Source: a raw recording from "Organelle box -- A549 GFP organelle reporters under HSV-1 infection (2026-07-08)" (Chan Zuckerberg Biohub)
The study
Live A549 human lung adenocarcinoma cells, each well carrying one GFP-tagged organelle marker, are left uninfected or given mCherry-tagged herpes simplex virus 1 (HSV-1) at MOI 3 and filmed on a spinning-disk confocal. The collection pairs organelle, label-free, virus and DNA images across many fields. With this marker there are 32 infected fields (wells B3, C3) and 18 uninfected control fields (A3, D3).

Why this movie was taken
It is one infected field among many, not chosen for what it shows. Top left: GFP-TOMM70, mitochondrial outer membrane, a maximum projection that may not span the cells' whole depth. Top right: label-free phase, one plane. Bottom left: the virus's mCherry, which fills infected cells, one plane. Bottom right: Hoechst (DNA), one plane. Seven frames, at 0, 3, 6, 9, 12, 15 and 18 h after virus was added; 0.351 µm per pixel. Fluorescence is reduced in size and shown at gamma 0.7 with fixed contrast; the brightest parts can saturate. Bleaching, drift and focus are uncorrected. Cells can move, divide or detach unseen between frames.

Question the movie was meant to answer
Do the mitochondrial marker, cell shape, viral mCherry signal and nuclear DNA stain change over 18 h after virus is added, and if so, when and in which cells?

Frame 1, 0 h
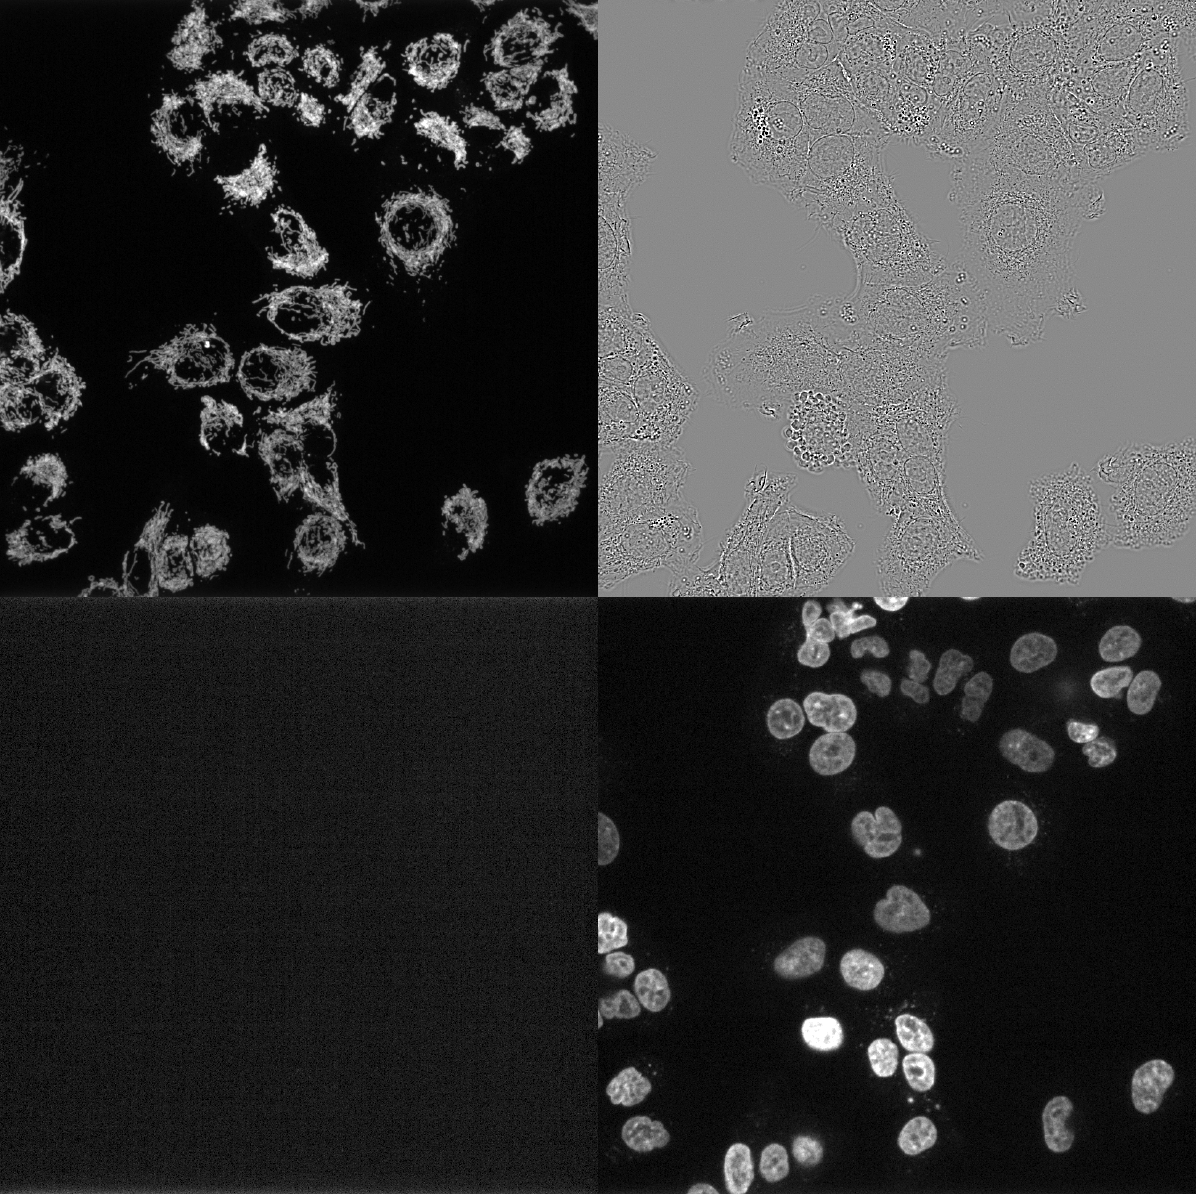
These A549 cells are epithelial-like lung tumour cells, attached in flat, spreading islands, and they have not yet made detectable viral product: mCherry is at background everywhere, as expected when virus has only just been added. GFP-TOMM70 sits in the mitochondrial outer membrane, where it helps receive proteins imported from the cytosol. It outlines threads and short rods crowded around each nucleus, with some reaching toward the cell edge, a network normally kept up by fusion, fission and transport along microtubules.

In other work, HSV-1 capsids travel along microtubules to the nucleus and release their DNA there; viral genes then take over transcription, and replication compartments displace host chromatin. The experiment asks how mitochondria, cell shape and DNA follow that takeover. If MOI 3 holds in this well, about 95% of cells should receive infectious virus, though not necessarily in synchrony.

Most nuclei show textured chromatin with darker patches, probably nucleoli, and several are lobed, so the starting population is already varied. One cell in the central island is packed with coarse vesicles or blebs, has a sparse mitochondrial crescent and a compact, intensely Hoechst-stained nucleus. It is probably stressed or dying, too early to blame on viral replication.

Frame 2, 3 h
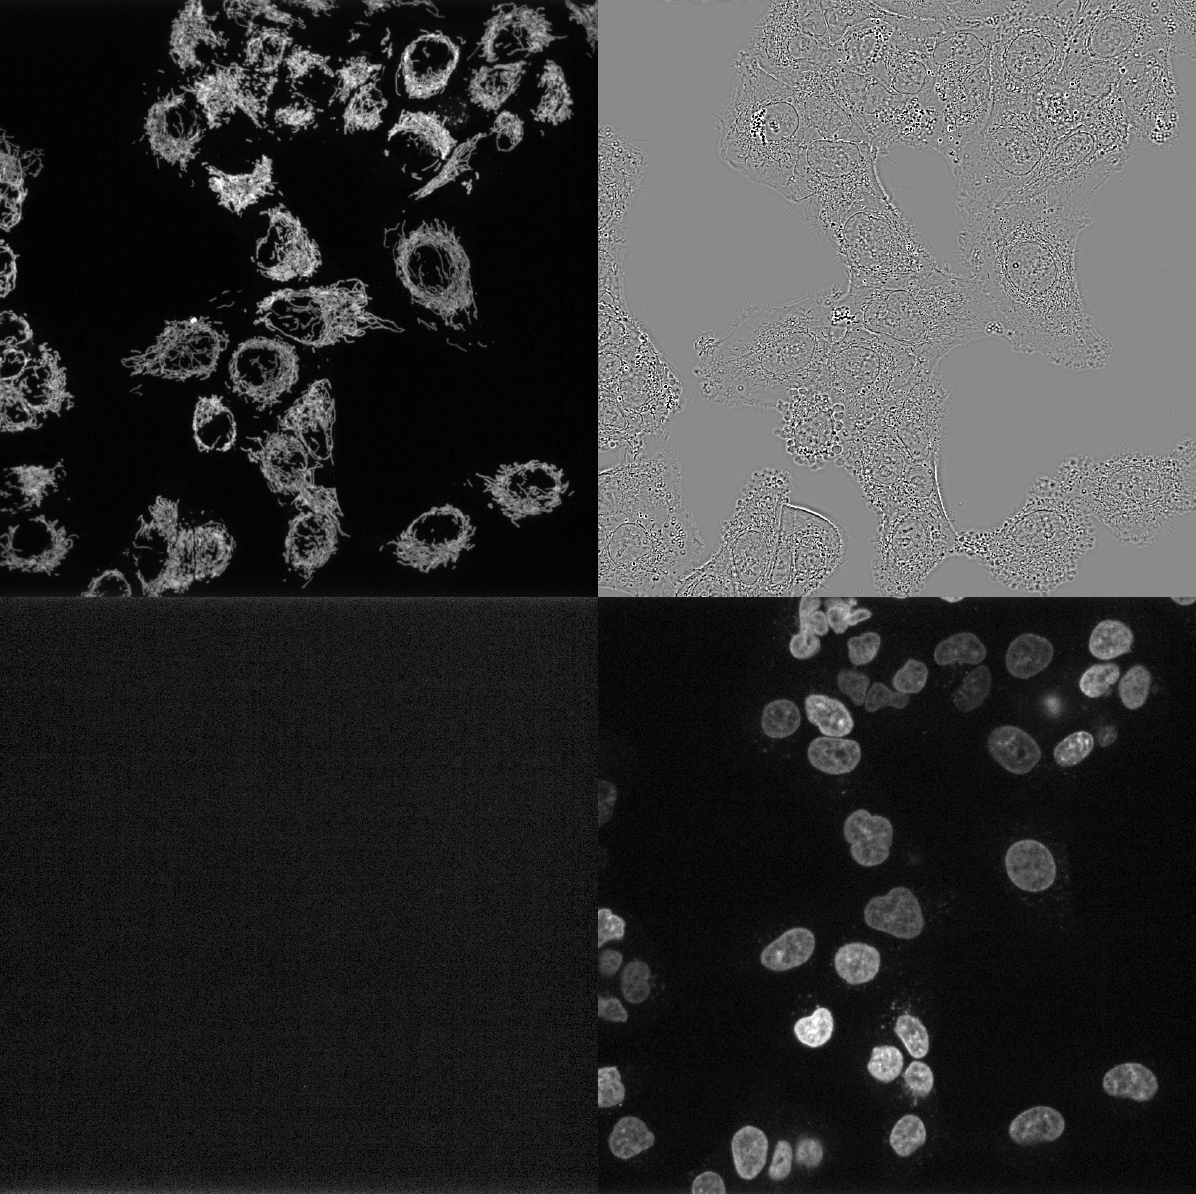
The mitochondria have lengthened across the field: in most cells the short rods of 0 h are now longer, smoother GFP-TOMM70 threads, some reaching toward the cell edge, and free mitochondrial ends per unit length have fallen by about 13%. Fusion has probably outpaced fission. mCherry is still at background, so no single cell can be called infected, but two other virus-treated fields change the same way (11 and 17% fewer ends), while three uninfected fields stay level or rise by up to 4%. An early response to virus, or to something else in the inoculum, is therefore likelier than plain recovery from handling.

The cells remain healthy enough to crawl and spread. The large cell beside the central island has elongated, and a previously separate cell has moved up to the island's lower tip. Nuclei keep their textured chromatin, with no clear displacement toward the rim.

The vesicle-packed cell is less clearly dying than I suggested: it remains attached, its vesicles have thinned, and its mitochondria now ring a notched, still bright nucleus.

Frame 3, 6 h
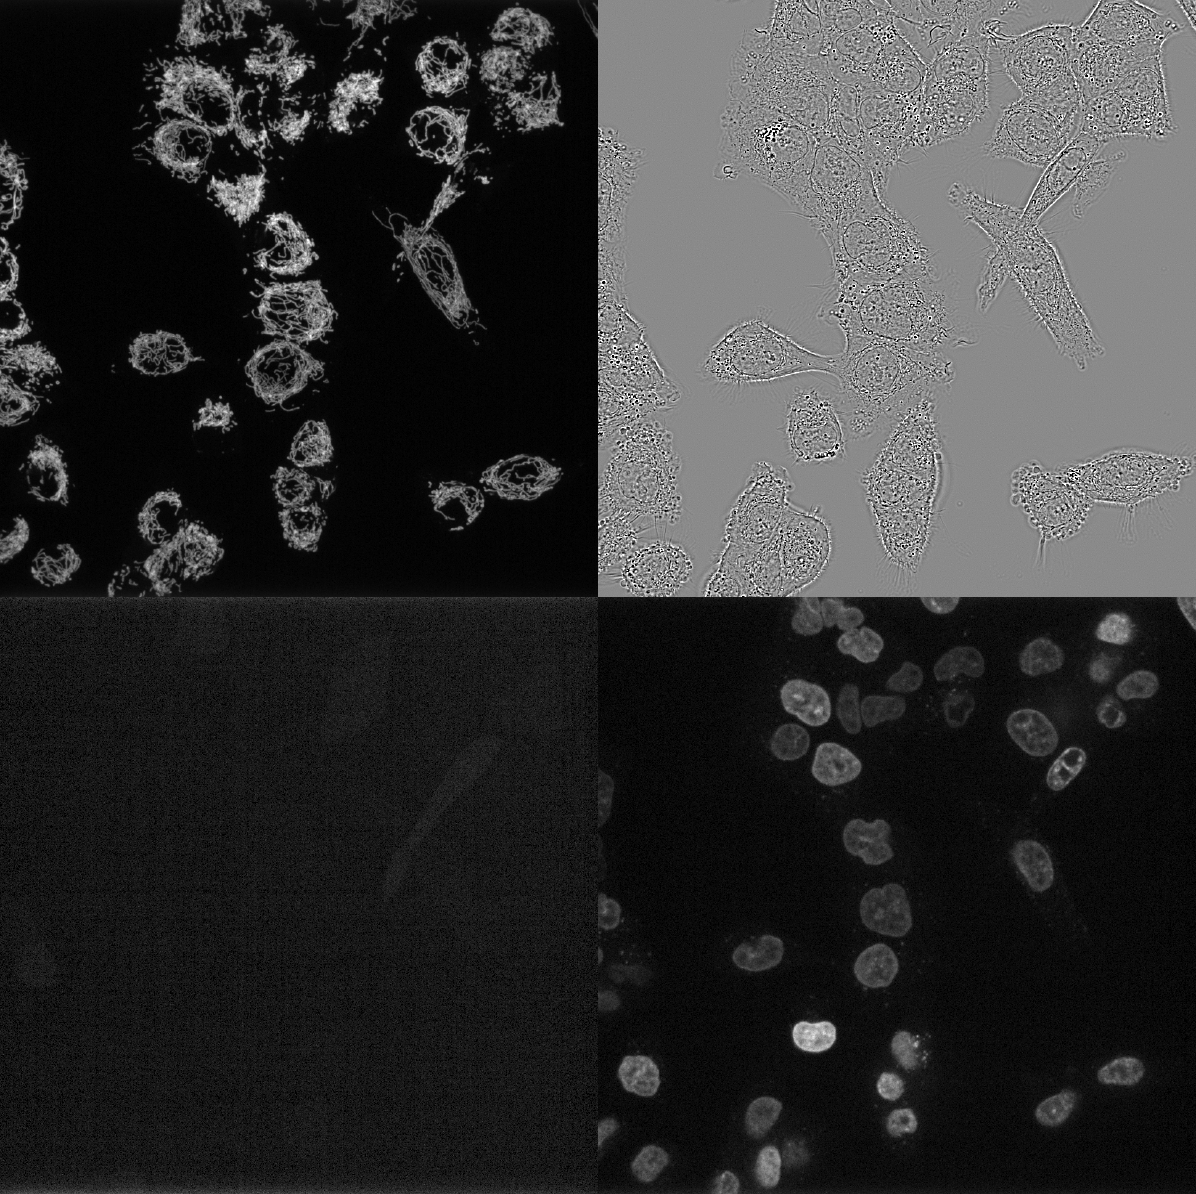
The first cells have now made detectable viral product, and the infection is reshaping them. Faint mCherry fills a slender cell crossing the large cell beside the central island, with weaker signal in a few others. The slender cell's nucleus has hollowed: Hoechst-stained chromatin now borders dark cavities, as expected if viral replication compartments are displacing host DNA. Other hollow nuclei, in the upper island, at its outer side and in a lower cluster, also lie in areas of very faint mCherry, so nuclear change and first detectable reporter coincide within this 3 h interval.

Many cells have pulled in their flat margins, leaving fine retraction fibres and opening gaps between neighbours; the large cell has narrowed to a spindle. The cells cover about 12% less surface than at 0 h, whereas uninfected fields have gained 6 to 16%, so general stress of imaging is an unlikely cause. Many retracting cells are still mCherry-negative, which points to early infection below detection or another effect of the inoculum, probably acting through weakened adhesion and cytoskeletal remodelling.

Mitochondria draw in with the cells, but many remain long threads, arguing against general fragmentation. The vesicle-packed cell has contracted, its visible mitochondria reduced to a small cluster.

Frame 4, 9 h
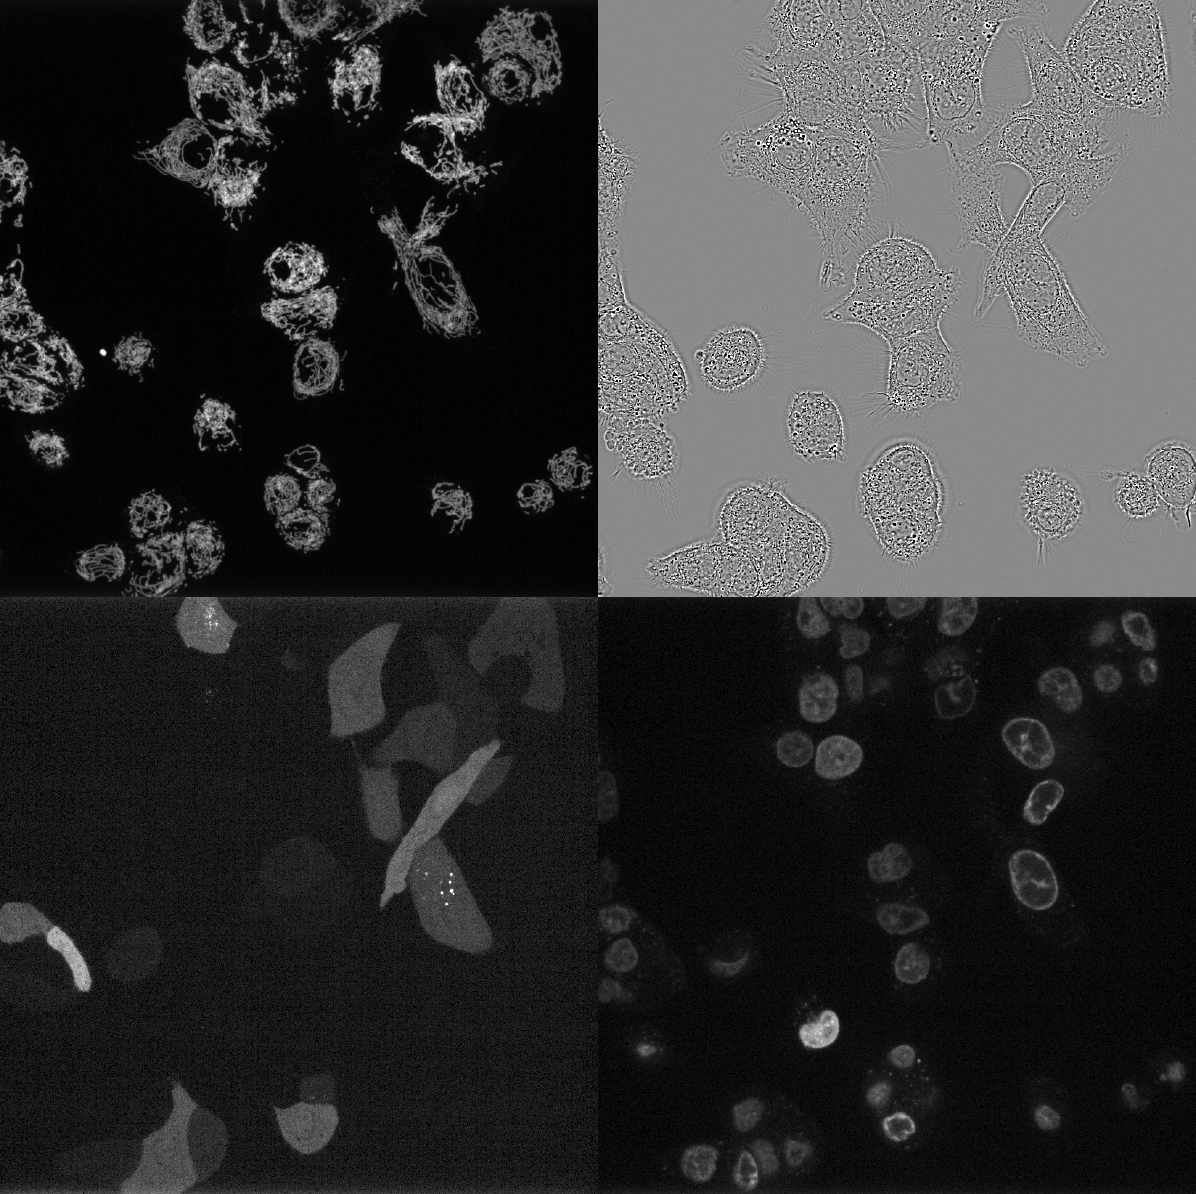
Viral gene expression has taken hold between 6 and 9 h, but unevenly: about half the cell-covered area now contains mCherry, from faint to strong, while the rest remains at background. Differences in genome dose and start time probably contribute; in other work, reporter onset varied by more than 3 h between cells even at MOI 5 (PMC5671993). Bright mCherry puncta in the large cell lie within its nuclear outline, so they could be intranuclear aggregates, or cytoplasmic material just above or below the nucleus.

That cell's nucleus has been reorganised: Hoechst-stained chromatin now lines the rim, with a thin remnant inside. Its mCherry-positive neighbours in the slender cell and just above show similar rims, strengthening the case that replication compartments are displacing host DNA.

Rounding does not track reporter level. The strongly positive slender cell stays elongated, and the large cell has broadened again, so its narrowing was reversible. The formerly tailed cell has rounded with faint mCherry, as have mCherry-negative cells. In the lower clusters, sharp mCherry borders between tightly packed cells argue against fusion.

Mitochondria gather in rounded cells but remain long threads in the large infected cell, so nuclear takeover has not required fragmentation.

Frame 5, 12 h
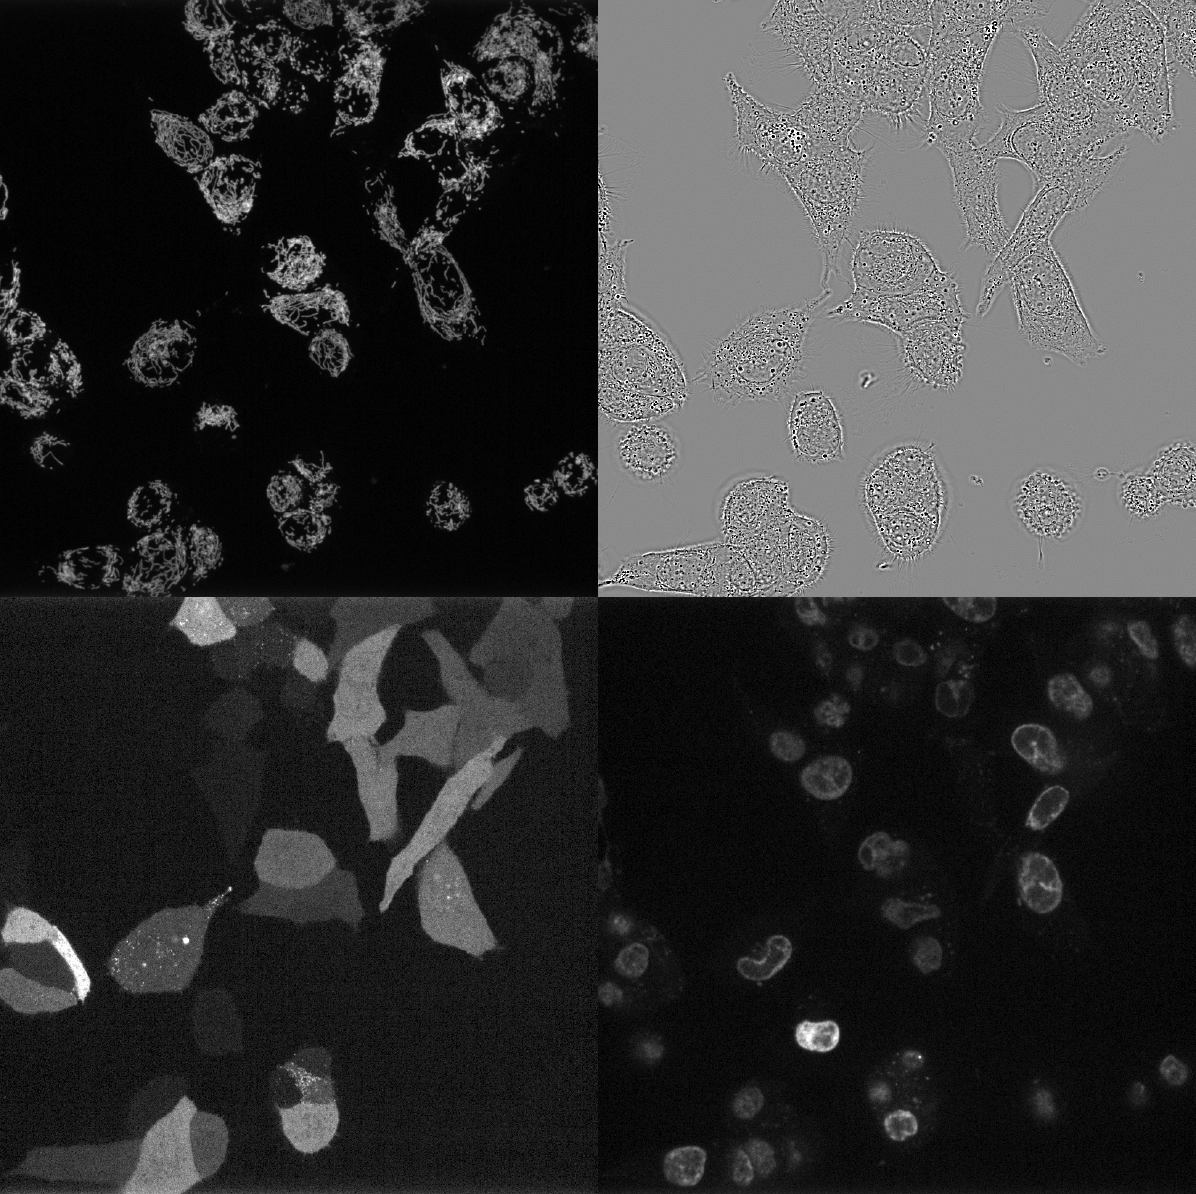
Viral gene expression has spread and strengthened: most cells in the upper-right island now contain mCherry, and two adjoining cells of the central trio have brightened while the third stays near background. Sharp reporter steps between touching cells still argue against fusion.

The faintly positive rounded cell, once tailed, has spread again and regrown a tail as its mCherry rose and formed puncta. Its curved nucleus now has a Hoechst-stained rim, so rounding was reversible even as infection advanced. The tapered cell above it has barely detectable mCherry but patchy, rim-weighted chromatin, supporting nuclear change before strong reporter.

Long mitochondria persist in the large infected cell. In several rounded lower cells, threads have become shorter rods, including one without clear mCherry, so increased fission may reflect early infection or general stress.

The vesicle-packed cell now shows faint mCherry, so it was probably still able to make protein, weakening my early suggestion that it was dying.

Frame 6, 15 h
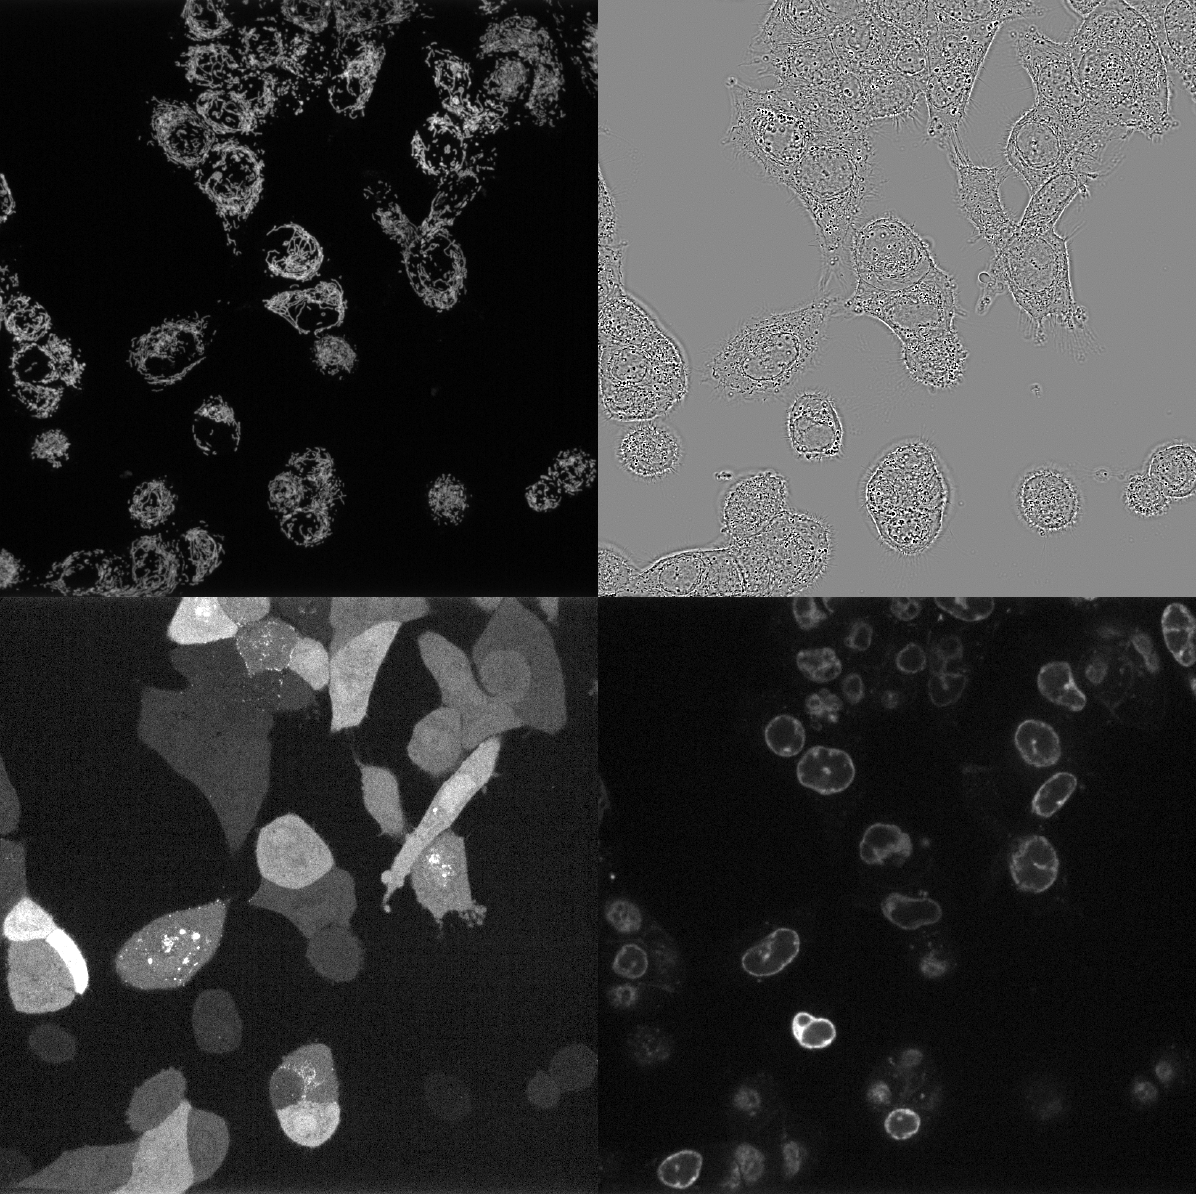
Infection has now reached nearly every visible cell: the third cell of the central trio and several rounded lower cells that were near background at 12 h contain faint mCherry. Slow primary infection or spread from neighbours could explain these late starters. As the third trio cell turns positive and rounds, its long threads give way to a dense mass of short mitochondrial pieces, so fission may accompany early infection there, though rounding also crowds the network. The lower cells' delayed signal likewise makes infection a plausible cause of their earlier short rods.

The tapered upper cell has gained clear mCherry as nuclei in that area acquire sharp Hoechst-stained rims, so reporter and nuclear reorganisation advance together. The vesicle-packed cell's bright nucleus now surrounds two hollow lobes, consistent with replication compartments displacing chromatin.

The large infected cell has shortened, frayed at its trailing edge and drawn its mitochondria around the nucleus, many now short pieces beside remaining threads. Its brightest mCherry puncta lie within the nuclear outline; the formerly tailed cell has withdrawn its tail, and its larger puncta also lie mainly within the nuclear outline. Nuclear aggregates, or cytoplasmic material above or below the nucleus, could explain both.

